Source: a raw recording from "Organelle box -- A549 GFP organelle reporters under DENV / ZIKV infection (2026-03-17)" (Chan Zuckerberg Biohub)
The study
Live A549 human lung adenocarcinoma cells, each well carrying one GFP-tagged organelle marker, are imaged in 3D every 6 h on a spinning-disk confocal, either uninfected (two replicate wells) or with Dengue or Zika virus.

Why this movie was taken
It is one uninfected control field, well B4, of 17 control fields (wells A4, B4) listed beside 9 Dengue fields (well C4) with this marker. It was not chosen for what it shows. Left: GFP-tagged SLC3A2, a plasma membrane marker, in grey; maximum projection that may not span the cells' whole depth, gamma 0.7, brightest parts can saturate. Right: label-free phase reconstructed from brightfield, one plane. No channel reports infection; the machine-predicted nucleus and membrane channels are not shown. Scale 0.353 µm per pixel. Five frames, at 0, 6, 12, 18 and 24 h after the first frame; cells can move, divide or detach unseen between them. Contrast is fixed; bleaching, drift and focus are uncorrected. Fields of one well may overlap and are not independent replicates.

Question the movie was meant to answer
Without virus, what happens over 24 h to the cells' number, shape and arrangement, and to the SLC3A2 signal, as a baseline for infected wells?

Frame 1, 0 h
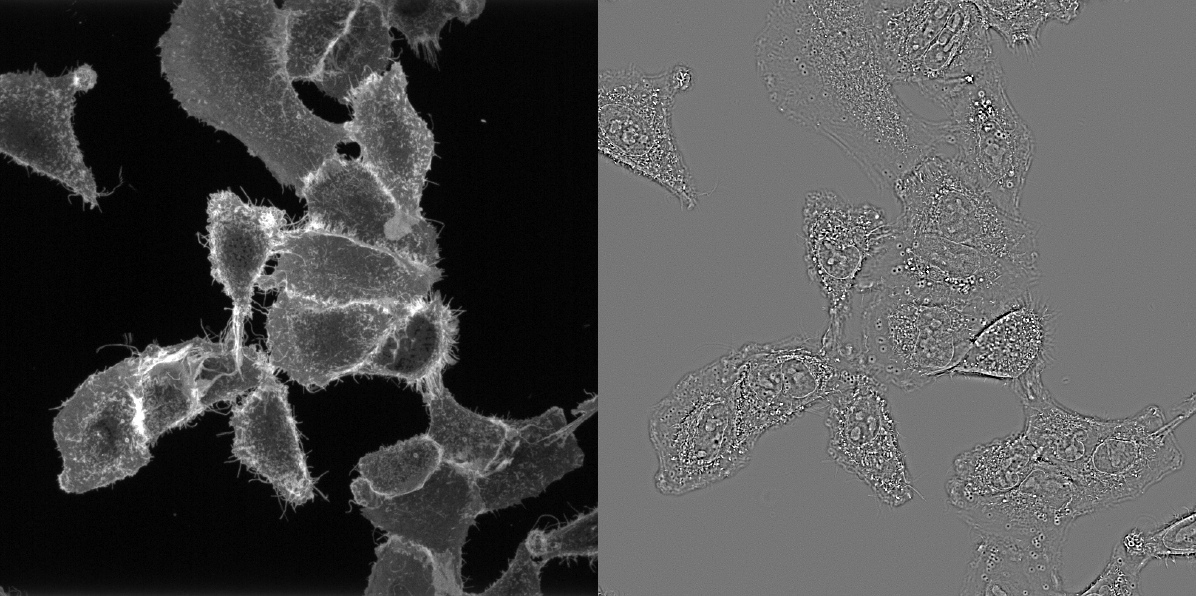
These A549 cells, a lung adenocarcinoma line with epithelial character, are making loose contacts in a subconfluent culture, with about twenty whole or partial cells, most in a branched chain, and bare substrate over roughly 55% of the field. SLC3A2 (CD98 heavy chain) is a single-pass glycoprotein. From other work, it pairs with light chains such as LAT1 and xCT to bring amino acid transporters to the surface, and it binds β1 integrins, linking nutrient uptake to adhesion and growth [PMC10562705]. Here it outlines the plasma membrane.

SLC3A2-GFP is brightest where neighbours meet, probably because two membranes stand upright and overlap there in projection, so this need not mean enrichment. It also marks fine surface protrusions, probably microvilli, and fringes of filopodia or retraction fibres at free edges. One compact cell reaches the lower cluster through a narrow, fibrous process, suggesting traction or retraction. The large, flat cell at the top lacks bright edges, as a thinly spread margin would, but its interior signal is among the strongest. Some cells in the lower-right group are two to three times dimmer, so reporter level already varies.

Phase shows intact nuclei with nucleoli and granular cytoplasm in many cells. One cell at the chain's right edge is drawn up with a sharp boundary, fringing fibres and no nucleus resolved in this plane, so it may be rounding or still poorly spread. No cell is clearly dividing, and there is no widespread blebbing or detachment. With open space available, the next 24 h test how uninfected cells proliferate, migrate and maintain surface SLC3A2, the baseline for judging Dengue or Zika effects.

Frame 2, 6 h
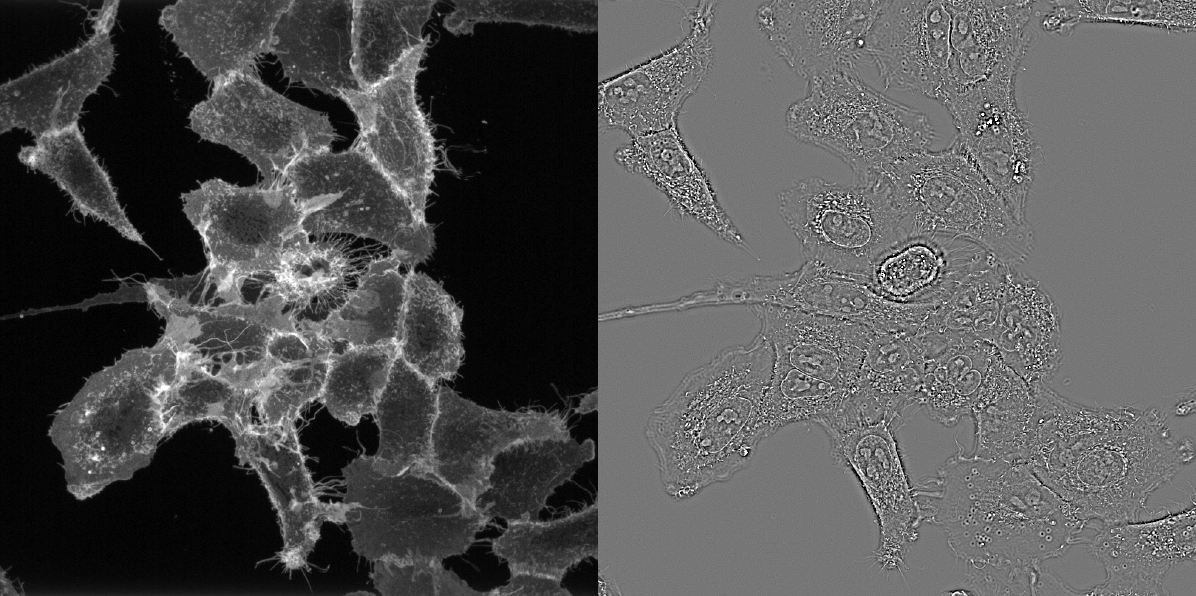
The culture is rearranging within six hours: cells have moved and spread until the lower-left group and the main chain form one crowded, branched cluster with little gap between them. The compact cell's fibrous bridge is gone, and its fate can't be traced across this interval. In the merged region, SLC3A2-GFP marks many fine fibres and brighter patches, probably lamellae overlapping in projection. A long, thin process of low SLC3A2 signal now runs from an equally dim, elongated cell in the cluster across bare substrate and out of the field. It could be outgrowth, or the trailing tail of a cell that has crawled in.

One cell at the centre has rounded up, showing a sharp phase boundary and radial SLC3A2-positive fibres still tethering it to its surroundings. This is probably mitotic rounding, when focal adhesions disassemble and retraction fibres form [PMC9106588]. Chromosomes aren't resolved, so early detachment remains possible; its dark centre may be the cell top lying outside the projection.

The single cell at the left edge is now two touching cells, through division or arrival. A flat cell as bright as the large one seen before still holds the upper part of its site, with another cell on its former lower ground, so it has probably retracted or divided. Surface SLC3A2 persists throughout, with no general loss.

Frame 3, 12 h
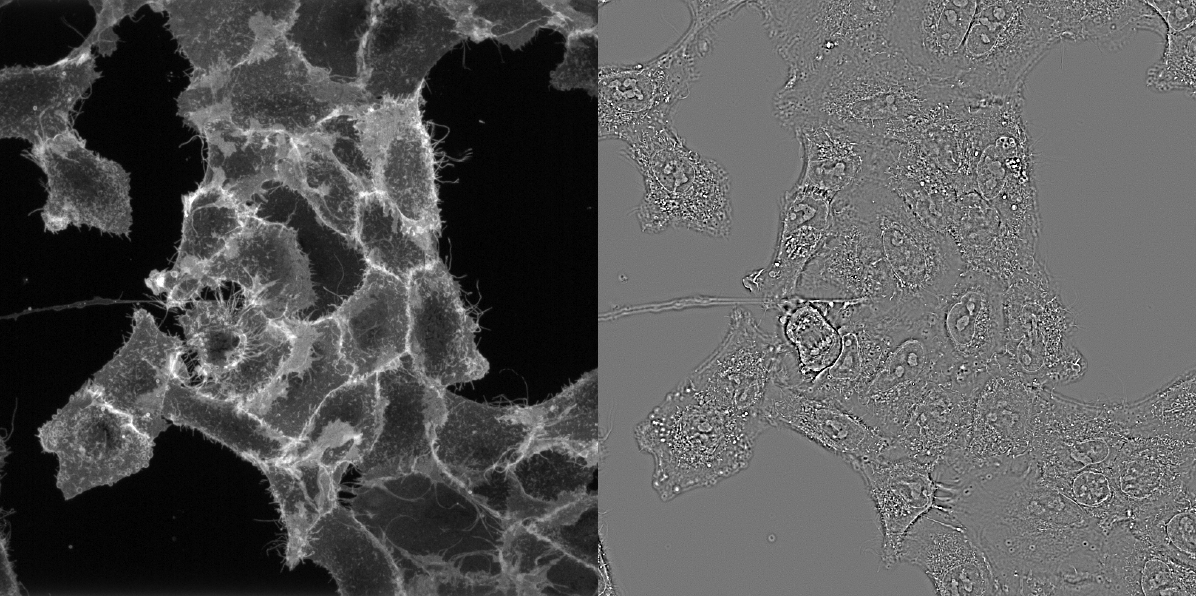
The cells are knitting into a more continuous epithelial-like sheet. Gaps between the central and lower groups have largely closed, and SLC3A2-GFP now traces long borders around polygonal cells, with brighter patches where lamellae probably overlap. The spindle-shaped cell at the left has drawn in its tail and spread.

The site of the 6 h rounded cell is now occupied by flat cells with intact nuclei, which fits completed division and respreading, though its daughters can't be identified. Another rounded cell sits nearby, tethered by radial SLC3A2-positive fibres. Its phase image shows parallel internal bands, possibly separating chromosomes, making mitosis the likelier reading. Six hours is long for one normal mitosis, so it is probably a different cell. A border now also splits the large lower-left area into two cells, through division or arrival.

One central cell is much dimmer than its neighbours despite a normal-looking nucleus, probably from lower reporter expression or flatter spreading. Elsewhere, surface SLC3A2 persists as crowding increases.

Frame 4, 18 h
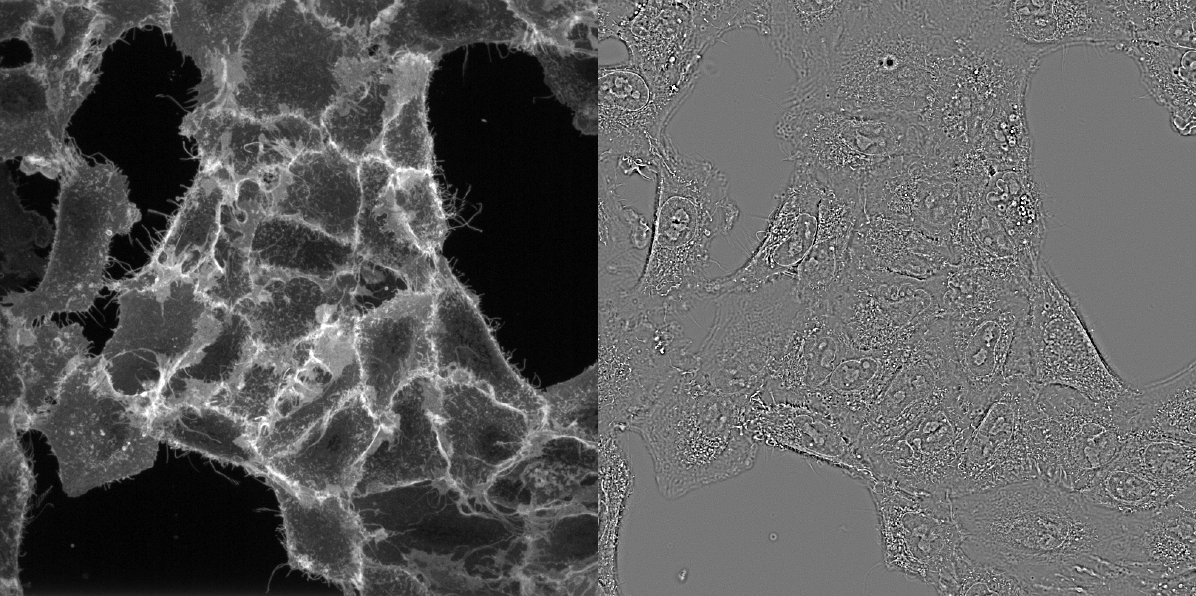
The sheet is closing bare space by spreading and by contact with cells from the left edge, and cells now cover about three quarters of the field. More cells occupy that side, through migration or division outside the field, and join the lower-left group. Where the long process crossed, a broad SLC3A2-positive sheet has spread into the gap. Its smooth surface and few phase granules suggest a thin lamella, probably driven by actin assembly.

The banded, rounded cell is gone and flat, nucleated cells fill its site, fitting completed mitosis and respreading, although no daughter pair can be traced. No clearly mitotic cell is visible now. The small SLC3A2-positive rings along the lower-left cell's margin have largely disappeared, so they were probably transient blebs or ruffles.

On the right, one cell has stretched into a taut, slightly concave edge, suggesting contractile tension, and this part of the margin has moved out over bare substrate. Of the dim central cell only a small, similarly dim patch remains nearby, so neighbours have probably slid over it or it has moved. A very dim cell has also appeared at the left edge, so reporter level varies between cells. Most keep strong border SLC3A2, without widespread blebbing or detachment.

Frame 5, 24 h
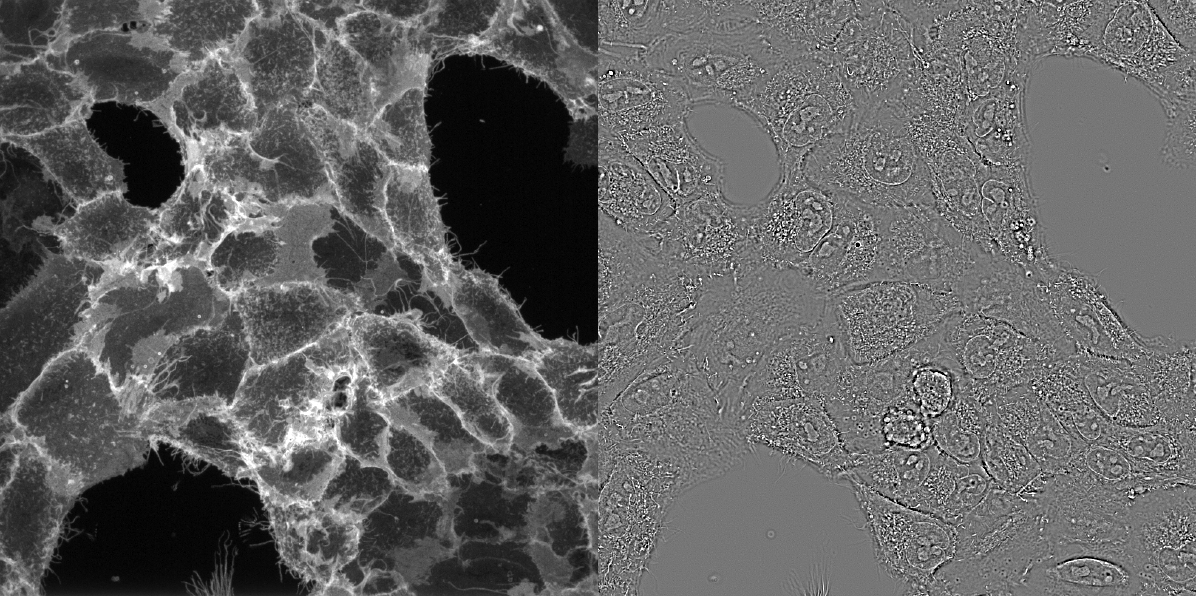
The uninfected cells are still knitting into an epithelial-like sheet and now cover about 83% of the field, up from 75%. The long gap at upper left has shrunk by about two thirds to a small oval hole, roughly 42 by 22 µm. The larger spaces at lower left and right have narrowed by only about a fifth to a quarter, so joining is far from complete. Their concave margins suggest spreading combined with contractile tension, possibly from actin cables that aren't labelled here. Cells are clearly more numerous and packed than at 0 h, about 45 whole or partial cells against about 20, through division, immigration or both.

Two rounded cells, each about 14 µm across, sit side by side in the lower centre. The SLC3A2-GFP projection has dark holes only over the smoother one, probably because its top lies outside the projection; the bubbled one lies over bright, clumped membrane signal. They could be daughters in late cytokinesis, but the bubbled surface could also mean apoptotic blebbing; the pair can't be resolved as either.

Smooth, scalloped SLC3A2-positive patches between cells are probably lamellae sliding over neighbours, so contact hasn't stopped motility. SLC3A2 still marks borders and microvillus-like protrusions, with no general loss. The 24 h baseline is therefore crowding and partial gap closure with sustained surface marker, and at most isolated death.

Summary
These uninfected A549 cells built an epithelial-like sheet from scattered groups by migrating, spreading and probably dividing. SLC3A2, which from other work couples amino acid transport to integrin adhesion [PMC10562705], marked their surfaces throughout. At 0 h, about twenty whole or partial cells lay mostly in a branched chain. By 6 h they had rearranged into a crowded cluster, with one rounded cell held by radial membrane fibres. By 12 h they shared long borders, and another rounded cell showed internal bands suggesting separating chromosomes. Flat cells later filled both sites, fitting mitotic exit and respreading, though no daughters could be traced. By 18 h cells on the left had joined the lower-left group, probably helped by thin lamellae. By 24 h the upper-left gap was a small oval hole, but a wide gap remained on the right and a smaller one at lower left. Cell cover rose steadily, from about 45% of the field to 55, 63, 75 and 83%.

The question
The movie answers this partly. Number: whole or partial cells rose from about 20 to about 45 by eye between 0 and 24 h, but the frames can't separate division from immigration. Rounded cells at 6 and 12 h support some division. Shape and arrangement: this is clear across all five frames, as isolated or loosely joined cells became packed polygons while still extending overlapping lamellae. SLC3A2: the marker persisted at surfaces and borders. Mean signal over cell-covered area dipped about 9% by 6 h and ended about 10% above its start, while the dimmer, mostly interior areas returned to their starting level. Border brightening partly reflects more contacts and overlap, so expression per cell wasn't measured. Two other uninfected fields, one from each well, also gained cover and mean signal. The bubbled cell at 24 h leaves isolated death possible. One field can't represent the well or establish a virus effect.

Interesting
1. The upper-left gap lost about four fifths of its visible area from 12 to 24 h, the right gap about a third. The right gap's upper margin stayed within about 5 µm while its lower margin advanced about 16 µm. From other work, concave edges favour contractile actin cables and convex edges favour crawling [PMC12527913], so a cable could hold the upper part, or the left may simply have gained incoming cells. Confidence in the difference is high, in the cause low. Test with an actin and myosin reporter, myosin inhibition and faster imaging.

2. Clustered, refractile vesicles appear along that margin in every frame. From 0 to 12 h they lie in what looks like one cell; at 18 and 24 h two neighbouring cells separated by an SLC3A2-positive border each hold a cluster. One lineage may have divided and shared them out, though no mitosis was caught there. They could be lipid droplets, lysosomes or lamellar bodies, but in one A549 study lamellar bodies were found after three weeks of culture and only uniform lipid droplets at day 11 [PMC5085087]. Confidence in persistence is moderate, in identity low. Test with neutral-lipid and LysoTracker dyes or electron microscopy.

3. A process over 50 µm long crossed bare substrate along nearly the same path at 6 and 12 h. Its SLC3A2 signal was as low as that of the dim cells in the cluster, well below most neighbours, so it may be the tail of a dim cell that crawled in; a cell-to-cell bridge remains possible. Confidence in its presence is high, in its role low. Test with wider, minute-scale imaging plus actin and tubulin labels.

